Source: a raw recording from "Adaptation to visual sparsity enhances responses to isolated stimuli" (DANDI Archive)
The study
The authors use two-photon imaging of genetically targeted optic-lobe neurons in living, head-fixed flies viewing light and dark patterns, and ask whether ON (brightening) and OFF (darkening) pathway neurons adapt to stimulus sparsity, that is, whether contrast changes are rare and isolated or dense.

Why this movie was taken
It is one of many recordings across cell types (others include L1, Tm1 and Mi1), made to compare visual responses along the pathways; it was not chosen for what it shows. A subset of direction-selective T4/T5 neurons express GCaMP6f (brighter = more calcium) by SPARC labelling (nSyb-PhiC31; R59E08 SPARC-I-GC6f; R42F06) in a female, 2-7 days old. One optic-lobe plane. Top: fluorescence, background-subtracted. Bottom: change from each pixel's clip median (grey none, white brighter, black dimmer). First minute of 17 min; 195 frames, each averaging 4 raw frames, about 0.31 s apart at the stated 13 frames/s (the file also carries a conflicting rate of 3). Stimulus identity and times, and scale, are not recorded. No motion or bleaching correction was added for this clip; paired black and white edges may be tissue motion, speckle is photon noise, and faint stripes stray stimulus light.

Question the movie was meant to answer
Does calcium in the labelled T4/T5 neurons change during visual stimulation and, if so, where and when?

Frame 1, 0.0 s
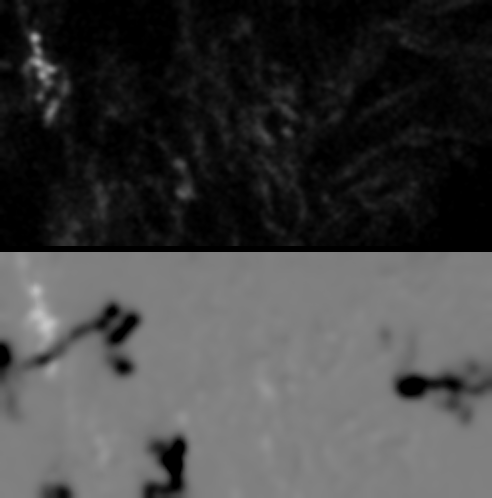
T4 and T5 neurons are the fly's first strongly direction-selective cells: from other work, T4 dendrites compare ON inputs across neighbouring columns in medulla layer 10, and T5 dendrites compare OFF inputs in the first lobula layer. Both send axons to the lobula plate, where each of four subtypes, tuned to one cardinal direction, fills its own layer. SPARC confines GCaMP6f to a random few of these cells, so single neurites can be followed. When a preferred edge passes, cholinergic input depolarises the dendrite, calcium enters through voltage-gated channels, and the sensor brightens. The experiment asks whether such responses depend on how sparse the contrast changes are.

At this moment the labelled cells seen through most of the minute are almost absent. A round, soma-like body with its neurite, a long process ending in short knobs, and a compact arbor are all darker than their medians and nearly invisible in the raw fluorescence, while one beaded arbor glows where the median is dimmer. Several cells falling silent while another fires could do this, but resting GCaMP6f should still outline the soma. More probably, the tissue or focus sits at a different depth, so this frame says little yet about calcium.

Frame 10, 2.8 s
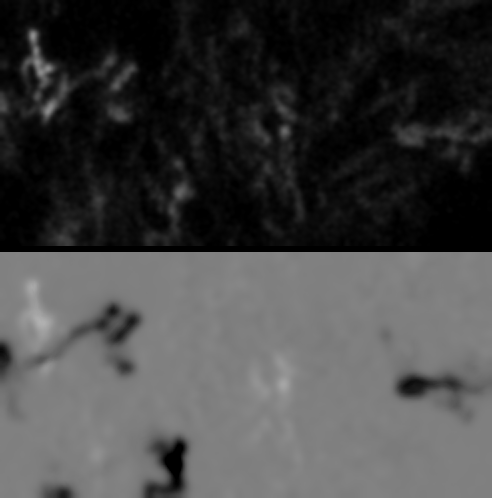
The labelled neurons are coming into view together. The soma-like body and its neurite are recognisable by about 0.9 s, and the long process and its knobs are plain by 2.8 s, though all are still below their medians. Calcium entering after a visual stimulus would more likely flare and decay at each cell's own time. A slow, shared emergence that includes the soma, where T4/T5 signals are probably weak, fits the focal plane settling toward its usual depth and supports the earlier reading. The beaded arbor stays bright but loses some of its beads, as expected if the plane is leaving it.

The cluster of neurites near the middle behaves differently, and its parts flare at different times. A bead and the streak above it rise from the first moment, peak at 0.6 s at about three times their medians and are largely down by 1.2 s. A second streak on the side facing the knobs then has its own peak at 1.5 s, while the bead is near its lowest, and fades by 2.2 s. Brief depolarisations in separate cells or branches, each opening calcium channels and then clearing, would give this order. A moving plane could also cross neurites in turn, so these remain candidate responses.

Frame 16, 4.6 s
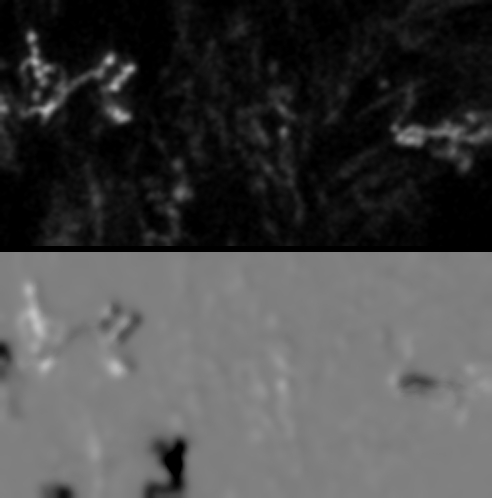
The cluster of neurites near the middle takes up calcium again: it jumps in brightness between 2.8 and 3.1 s, holds through 3.4 s, halves or more by 3.7 s and is nearly back by 4.3 s. A fast rise and slower fall fit a brief depolarisation opening calcium channels, then clearance and GCaMP6f decay. Because the same beads and thin branch flare twice, about 2.5 s apart, without a matching jump in the other labelled cells, a passing focal plane now explains them poorly; they are probably responses, perhaps to a preferred edge, though no stimulus record confirms it.

The long process, its knobs and the soma-like body instead keep sharpening together. By 4.6 s paired bright and dark edges line the knobs, so their gain looks like tissue settling into place. The soma-like body now shows a lumpy, hollow outline, either cytoplasm around an unlabelled nucleus or a looped terminal, so its identity is uncertain.

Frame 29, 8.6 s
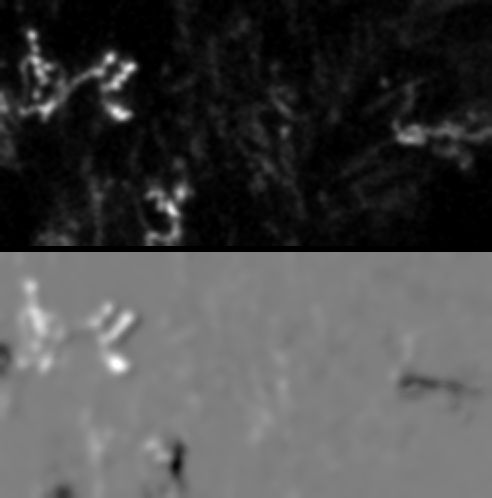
The labelled terminals step up together at the end of this interval, most probably because the tissue reaches a new depth, although some calcium entry at the knobs is not excluded. The knobs fade after 4.6 s, stay below their medians through 7.4 s, recover by 8.0 s and are above them by 8.6 s, with the beaded branch beside them. The compact arbor near the lower edge more than doubles over the same 0.6 s or so, and thin branches beside it that were almost invisible come into view. Separate cells and unlit branches appearing at once, with a small sideways jump at 8.3 s, fit a plane change better than a shared depolarisation.

The lowest knob gains most, the upper knobs less, and the process leading to them only slightly. Calcium entering at presynaptic boutons, where T4/T5 axons release transmitter, would produce that gradient, but so would a plane moving onto the knobs. The soma-like body gains only a little, and one limb of the lower arbor is still below its median, so depth does not change equally everywhere.

Because the knobs fell back before this rise, their gain at 4.6 s was not simply steady settling, as I suggested.

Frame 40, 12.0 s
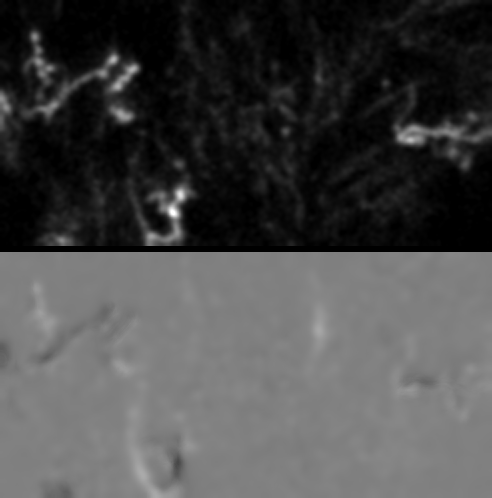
The terminals hold their high signal for over two seconds, then lose nearly all the excess between 10.8 and 11.4 s. Sustained calcium entry followed by clearance could produce this, since GCaMP6f falls by half in about 0.4 s in fly larval motor boutons [PMC4846379]. However, the rest of the field steps too: the soma-like body, dim throughout the plateau, returns toward its median, the lower arbor's left limb fades as its right limb partly recovers, the thin branch beside it vanishes again, and the knobs end slightly displaced. A tissue shift that returned explains opposite changes in separate cells better than one shared response.

By 12.0 s a smooth neurite beside the lower arbor is visible along much of its length, probably having entered the plane. A short stretch of thin neurite to the right of the middle cluster also brightens, in steps at about 10.5 and 11.7 s. The first step comes before the field-wide shift and could be calcium entry, but the larger second one nearly coincides with the smooth neurite's appearance, so focus is at least as likely there.

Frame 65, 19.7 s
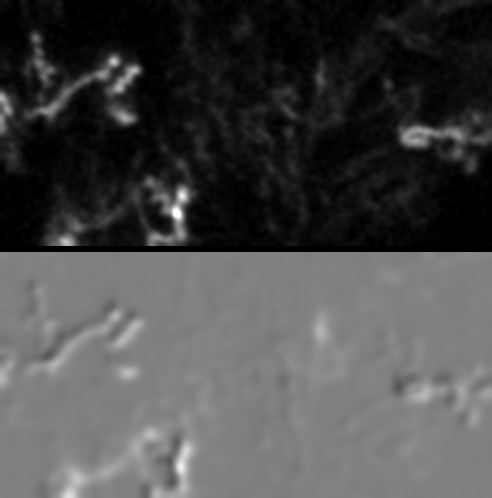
Brief calcium rises probably pass through several middle neurites, while the brightly labelled terminals mostly move through the focal plane. A beaded neurite on the side facing the knobs brightens nearly threefold at 12.9 s and is back by 13.5 s. A streak in the middle cluster doubles at 13.2 s and is gone by 13.8 s. Another stretch near the beaded neurite is raised from 14.2 to 14.8 s. Each rises and falls within about a second at its own time, as separate cells depolarised in turn would.

The knobs gain at 13.2 s, fall below their medians at 14.5 s, gain at 17.2 s, fall at 18.5 s and gain again. A thin branch running from the swelling at the lower edge to the lower arbor comes into view from about 12.9 s. By 19.7 s, widely separated cells carry bright and dark edges on matching sides, so they have moved together.

The short neurite right of the middle cluster stays at about two to four times its median throughout. Over these seconds the smooth neurite also stays in view, so a favourable depth may explain much of this plateau. Its dips near 12.9 and 16.0 s, when the smooth neurite is strong, leave room for repeated calcium entry of its own.

The soma-like body keeps its hollow loop and shows a second ring along its neurite, which makes a looped terminal likelier than a soma.

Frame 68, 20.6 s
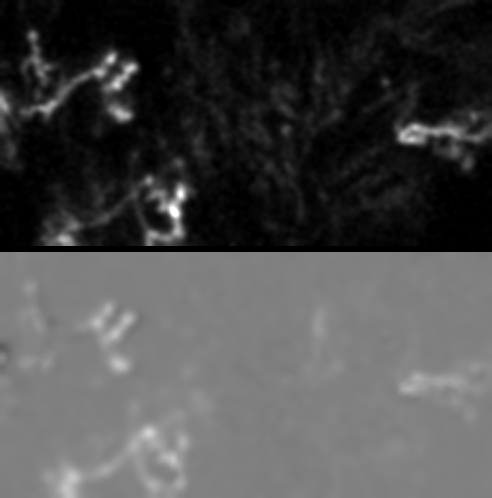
Calcium may fall in the short neurite right of the middle cluster: it stays well above its median at 20.0 s, loses about half of that excess by 20.3 s, and regains only a little by 20.6 s. The other cells carry nearly the same bright and dark edges at 20.3 s as at 19.7 s, so the tissue had come back to a similar position, yet this neurite was clearly dimmer. Calcium clearance and GCaMP6f decay would do this. The smooth neurite also dims slightly at 20.3 s, though, so a small difference in depth could contribute.

The knobs, the lower arbor and the looped terminal are all above their medians at 20.6 s with little edge pairing. The knobs gain more than the long process leading to them, as calcium entry at boutons would produce. However, the smooth neurite sharpens at the same moment, so a shared focus change is at least as likely. One frame cannot separate the two.

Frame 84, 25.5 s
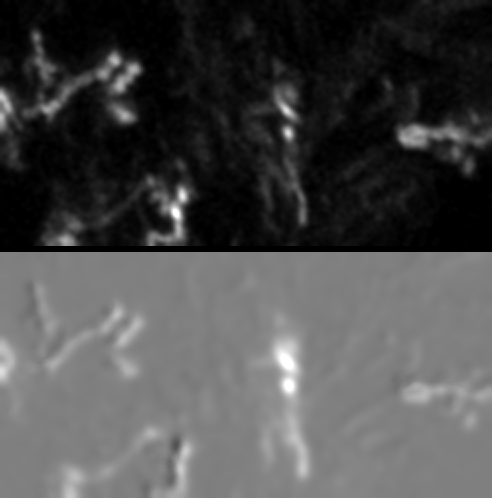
Calcium surges in the middle cluster of neurites, the clearest response so far, and its parts light up in order. The long lower branch starts first, at 24.9 s, and peaks at 25.2 s at nearly four times its median, while the beads and the streak above them are only beginning to rise. By 25.5 s the bead and streak reach about four times theirs. They were already faintly visible at 20.6 s, so they brightened in place rather than entering the plane, and no other cell gains comparably as the tissue shifts sideways at 25.5 s. Depolarisation opening calcium channels best explains this, probably after a preferred edge, and supports the earlier flares as real. The order could mean activity spreading along one neurite, or two cells driven about 0.3 s apart. A fainter parallel branch also rises.

Just before, calcium probably rises at one terminal. The lowest knob, already raised since about 20.9 s, brightens again at 24.3 s together with a fine side branch beside it that gains about fourfold. Both fade over the next 0.6 to 0.9 s. The upper knobs and beaded arbor barely change and the tissue hardly moves, so local calcium entry at a bouton fits better than depth, though a brief tilt of the plane is not excluded.

The short neurite right of the cluster is close to its median by about 22.5 s.

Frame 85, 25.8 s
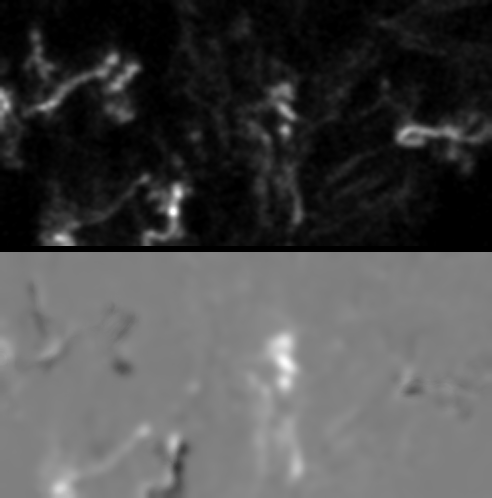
Calcium is probably already clearing from most of the middle cluster, though it stays far above its median. Its lower bead, the bright streak above it and the long branch all lose about a fifth of their brightness within 0.3 s, which fits calcium extrusion and GCaMP6f decay after a brief depolarisation. The tissue meanwhile jerks back: the lower arbor's bright and dark edges swap sides. The cluster staying bright through that reversal strengthens the case for a real response at 25.5 s, but the shift may also account for part of the dimming. The cluster's uppermost patch instead brightens further, to about three times its median, and the parallel branch becomes stronger and more continuous, through later calcium entry, a neighbouring cell or a changed depth.

The knobs and looped terminal, raised since about 20.6 s, lose that gain as the tissue moves, and the lowest knob drops below its median. Their long gain therefore depended at least partly on position and depth.

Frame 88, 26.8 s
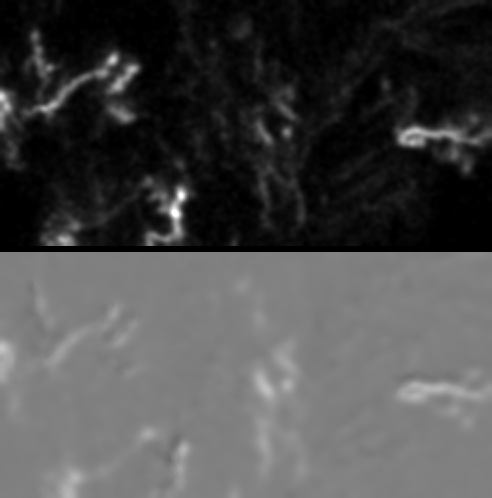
Calcium keeps clearing from the middle cluster while a neighbouring neurite probably takes its turn. The cluster's uppermost patch, which had lagged, now fades with the streak, bead and long branch; half or more of the excess over resting signal is gone by 26.5 s, and most of the patch's by 26.8 s. The thin branch running to the lower arbor stays visible until then, so depth changed little and decay of the calcium signal explains the fade better than movement. The bead and streak fall by half in 0.6 to 0.8 s, a little slower than GCaMP6f alone in fly larval boutons, about 0.4 s [PMC4846379].

The parallel branch peaks later: its upper streak brightens sharply by 26.2 s, to three times its median, its lower stretch is strongest near 26.5 s, and both remain above their medians at 26.8 s. A moving edge reaching an adjacent receptive field slightly later could produce this order in two T4/T5 cells, but these may be one cell's branches, and the sideways jolt at 26.2 s could have added to the streak's gain.

At 26.8 s the knobs and looped terminal gain together as the thin branch dims, which fits a depth shift more than shared calcium entry.

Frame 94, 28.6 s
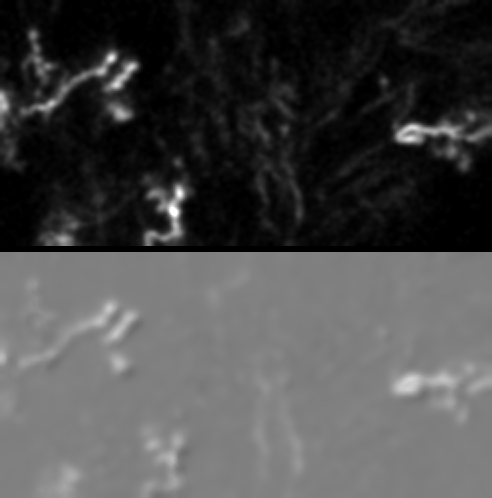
Calcium in the middle cluster finishes clearing, ending the response that began at 25.5 s. Its upper streaks and bead lose much of their excess by 27.4 s, linger at 27.7 s and are nearly back at their medians by 28.3 s. This tail is slower than GCaMP6f decay alone, so weak calcium entry probably continued. The last step, after 27.7 s, coincides with the smooth neurite fading, so depth may contribute. At 28.6 s the two long lower branches rise slightly, but the tissue has moved again.

The knobs and looped terminal stay above their medians from 27.1 s, both when the smooth neurite is clear and after it fades. That weakens my reading at 26.8 s of one simple depth shift. The long process gains and loses brightness with the movement while its knobs hold theirs, as sustained calcium in boutons could produce, though without a stimulus record or a fixed depth this remains tentative.

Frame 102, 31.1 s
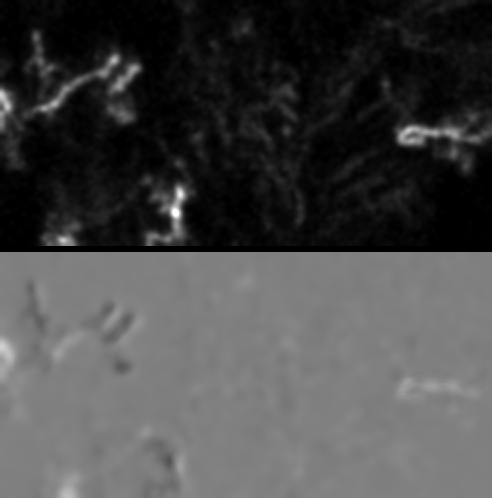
The high signal in the knobs and looped terminal ends over this interval, but falling calcium is not needed to explain it. Both stay above their medians through 29.8 s, weaken by 30.2 s, and the knobs drop below theirs by 31.1 s. Calcium clearance would dim the terminals in place. Instead the knobs and the beaded branch beside them end displaced in the same direction, and the loop's filled-in gain thins to an outline, as if the tissue had moved sideways and changed depth. A ring-shaped profile at the edge brightens as more of it enters view. I therefore now give less weight to the sustained bouton calcium suggested at 28.6 s.

The middle cluster is a better candidate for calcium, with a small second response. The long lower branches are slightly raised at 28.6 and 28.9 s, the bead reaches about one and a half times its median at 28.9 s, and the streak facing the knobs peaks at 29.2 s at nearly twice its median and has faded by 29.8 s, before the larger shift. A brief new depolarisation, passing from branch and bead to the streak, would fit, though it is much smaller than the 25.5 s surge.

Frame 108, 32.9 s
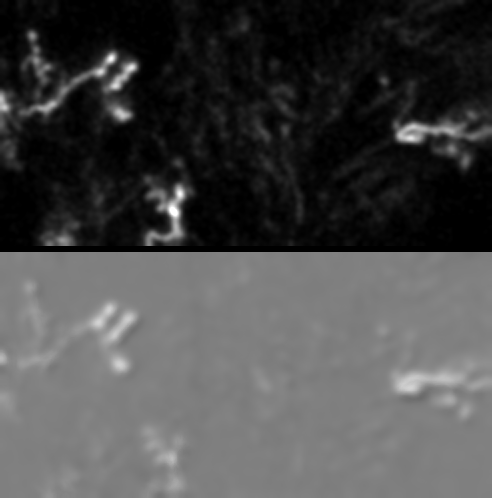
The labelled terminals brighten together at the end of this interval, but a return to an earlier depth explains it better than shared calcium entry. The knobs and the beaded branch stay below their medians through 32.3 s. The knobs then rise by 32.6 s and gain further by 32.9 s, with the beaded branch, looped terminal and lower arbor. A wide-field stimulus could drive several T4/T5 cells at once. However, the ring-shaped profile at the edge fades as the others gain, individual beads sharpen, and thin branches beside the lower arbor and looped terminal become visible, all expected if the plane has moved. The same group gained together at 8.6 and 20.6 s, so these joint rises probably share that cause.

Some bouton calcium remains possible: between 32.6 and 32.9 s the knobs gain while the process leading to them does not. The middle cluster shows only a faint streak at 32.9 s, too weak and brief to call a response.

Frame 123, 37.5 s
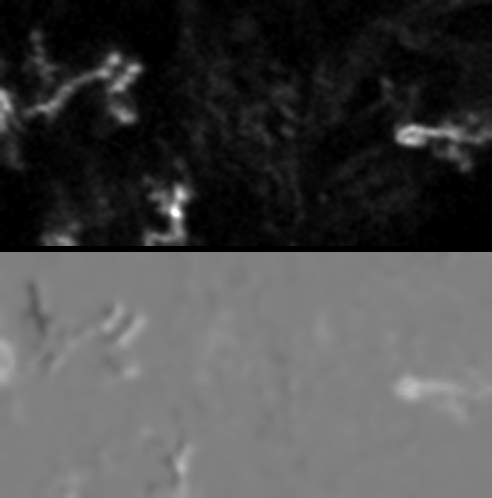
Calcium probably rises briefly in one part of the middle cluster. The parallel lower branch begins at 33.8 s, peaks at 34.2 s at about three times its median and is back by 35.1 s; the streak above it follows more weakly at 34.5 s. The bead, upper streak and long branch that led the 25.5 s surge stay near their medians, so a different cell or branch is active. In this branch the rise is at least as large as its own during that surge. The thin branch running to the lower arbor also appears by 34.2 s, so the plane has moved, but it remains visible to 36.0 s, long after the flare fades. Depolarisation followed by calcium clearance therefore explains the flare better than depth alone. Separately, a hooked neurite among the fine processes beyond the looped terminal doubles for a moment at 34.8 s, another possible response.

The short neurite to the right rises from 33.5 s, is strongest near 34.2 and 35.4 s, and is low by 36.6 s. It is raised during nearly the same seconds as the thin branch is visible, so depth may account for it.

The knobs hold their gain to 36.0 s, then weaken as the beaded branch darkens and the edge ring returns, so focus remains the likelier cause. The looped terminal stays above its median longer, leaving sustained calcium possible there.

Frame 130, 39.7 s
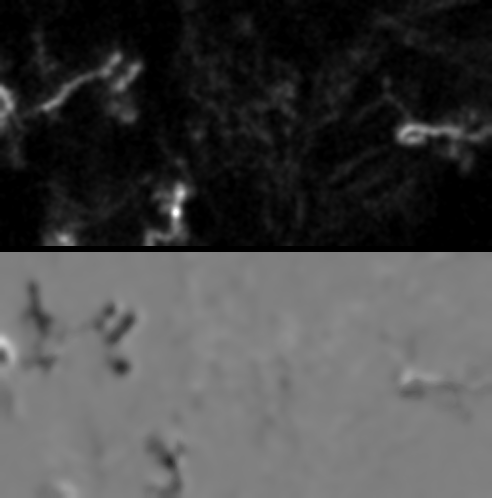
A beaded neurite among the middle neurites, on the side facing the knobs, probably takes up calcium briefly. Its string of beads rises above median at 37.8 s, persists at 38.2 s and is gone by 38.8 s. The tissue jolts between the first two of these moments, shown by the knobs' edges changing and returning, yet the beads stay bright, so local depolarisation followed by calcium clearance fits better than movement. The response is faint, and a small depth change could still contribute. The hooked neurite beyond the looped terminal also doubles at 37.8 s and falls back at once, as it did at 34.8 s.

The knobs and lower arbor drop well below their medians together at 39.1 s and stay low. The long process dims less, which alone might suggest falling bouton calcium, but the beaded arbor falls to less than half its median, the knobs lose their rounded beads, the edge ring sharpens and a thin branch near the looped terminal appears. A new depth explains this better. The looped terminal's gain fades over about 1.5 s, from 37.5 s to 39.1 s, leaving paired edges; the calcium suggested there at 37.5 s remains possible, but unproven.

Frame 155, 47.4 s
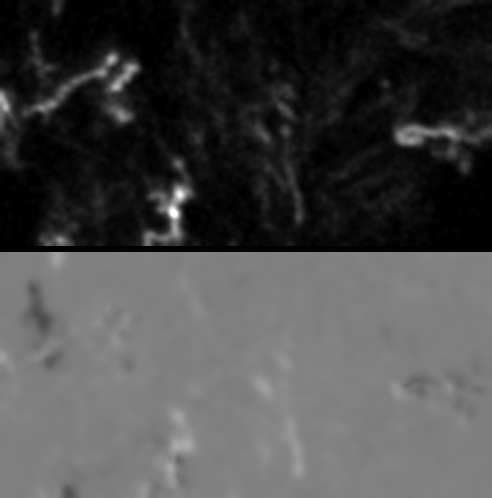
Calcium probably rises in several groups of neurites in turn. On the side of the middle neurites facing the knobs, a beaded neurite exceeds its median at 41.8 and 42.2 s and is back by about 43 s. The knobs are about as far below their medians as at 39.7 s, when it was not bright, so depth explains it poorly. It shares its beads with the neurite that flared at 37.8 s, so this is probably a repeat response.

A sharper event follows. A thin oblique neurite close to the short neurite, almost invisible until then, brightens about tenfold between 45.2 and 45.8 s and is nearly gone by 47.1 s. The middle cluster comes next: the bead and the streak above it rise at 46.2 s and peak at 46.5 s at nearly three times their medians, and a long neurite on the side facing the knobs brightens with them. The long lower branch rises more slowly, peaking at about 47.1 s at nearly twice its median, and the streak facing the knobs at 47.4 s. The terminals hardly change through 46.8 s, so these flares are probably calcium. At 25 s the long branch led the beads, whereas here it lags them, so the two are probably not one unit always driven from the same end.

The lower arbor's gain at 47.4 s has a dark edge, so movement probably contributes there.

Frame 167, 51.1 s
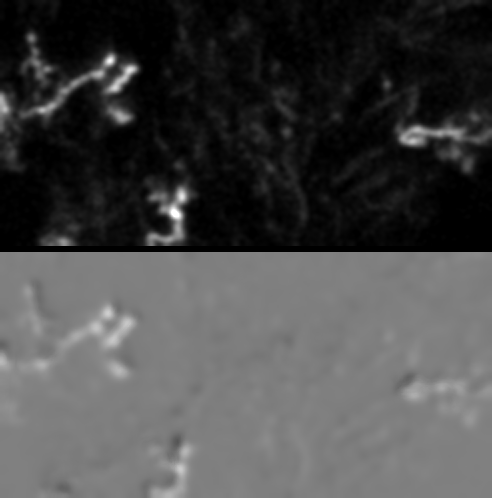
Calcium is probably clearing from the middle cluster at different rates in different neurites. The streak beside the beads, raised at 47.4 s, is near its median by 48.0 s, as GCaMP6f decay after a brief response would allow. The long lower branch stays bright to 48.0 s, weakens through 49.2 s and is almost back by 50.5 s. That tail outlasts the sensor's decay, so calcium entry probably continued weakly or repeated. A second branch beside it is raised at 49.2 s, as the first fades, which could mean a neighbouring cell or branch driven later. However, the knobs and looped terminal carry changing edge pairs meanwhile, so movement may contribute to this weak gain.

By 51.1 s the knobs, beaded branch, looped terminal and lower arbor brighten together, although the knobs were below their medians at 50.5 s. The beaded branch sharpens into separate beads and thin branches appear beside the loop, so this again looks like a returning depth rather than shared calcium entry.

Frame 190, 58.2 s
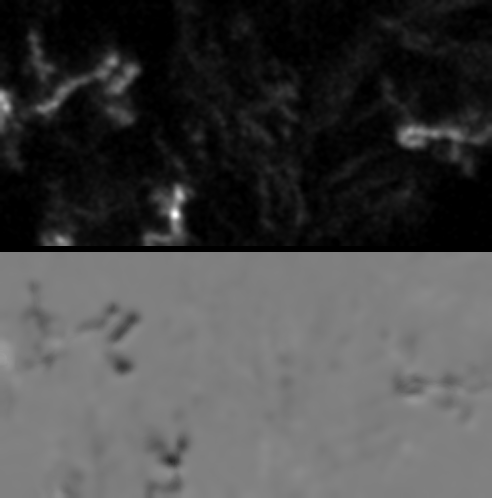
The fine neurites show only small candidate calcium responses over these seven seconds. The middle neurites stay near their medians for most of it while their beads and thin branches remain faintly visible, so the plane has not simply left them; perhaps no preferred edge crossed their receptive fields. Near the end, the hooked neurite beyond the looped terminal doubles from 57.2 to 57.8 s and is gone by about 58.5 s. Its earlier brief flares at 34.8 and 37.8 s make a repeat response plausible. The parallel lower branch of the middle cluster is also raised at 57.8 s only, but the tissue jolts sideways at that moment, so this is weaker evidence.

The knobs and looped terminal hold their gain to 56.9 s, but dark edges develop beside them from 54.8 s, and the lowest knob loses its gain at 54.8 s and regains it by 55.7 s while the upper knobs stay bright. Boutons could differ in calcium, but the matching edges point to a sideways shift. By 58.2 s the knobs, beaded branch, loop and lower arbor all drop below their medians. The knobs blur, a different thin branch appears beside the loop, and the profile at the edge brightens, so lost focus explains this better than shared calcium clearance. That supports a depth-related origin for the gain at 51.1 s.

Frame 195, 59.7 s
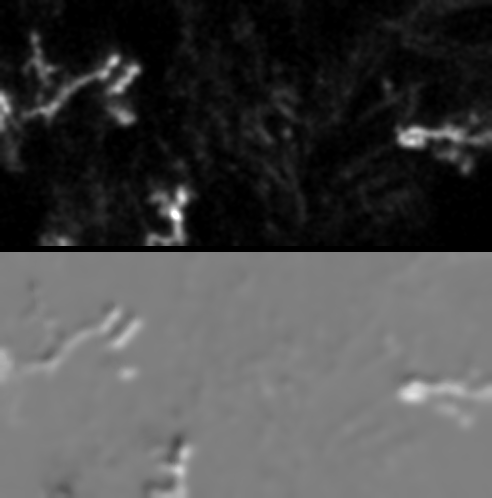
The labelled terminals regain brightness as the tissue returns toward its earlier depth and shifts sideways, so shared calcium entry is not needed to explain it. The knobs stay below their medians at 58.5 s, carry paired edges at 58.8 s, lose most of them by 59.1 s, then sharpen and exceed their medians by 59.7 s. The long process, lower arbor and looped terminal end with dark edges on the same side, and separate beads and a different thin branch beside the loop reappear. The loop rises earlier, slightly above its median by 59.1 s while the knobs are still below, and fills in most strongly, so some calcium of its own remains possible there.

The middle neurites stay near their medians; one bead sharpens at 59.7 s, too little to call a response. Over the minute, then, their brief, separately timed flares, clearest at 25.5 s, remain the best evidence for calcium responses. Without stimulus times, neither their visual cause nor any adaptation can be judged.

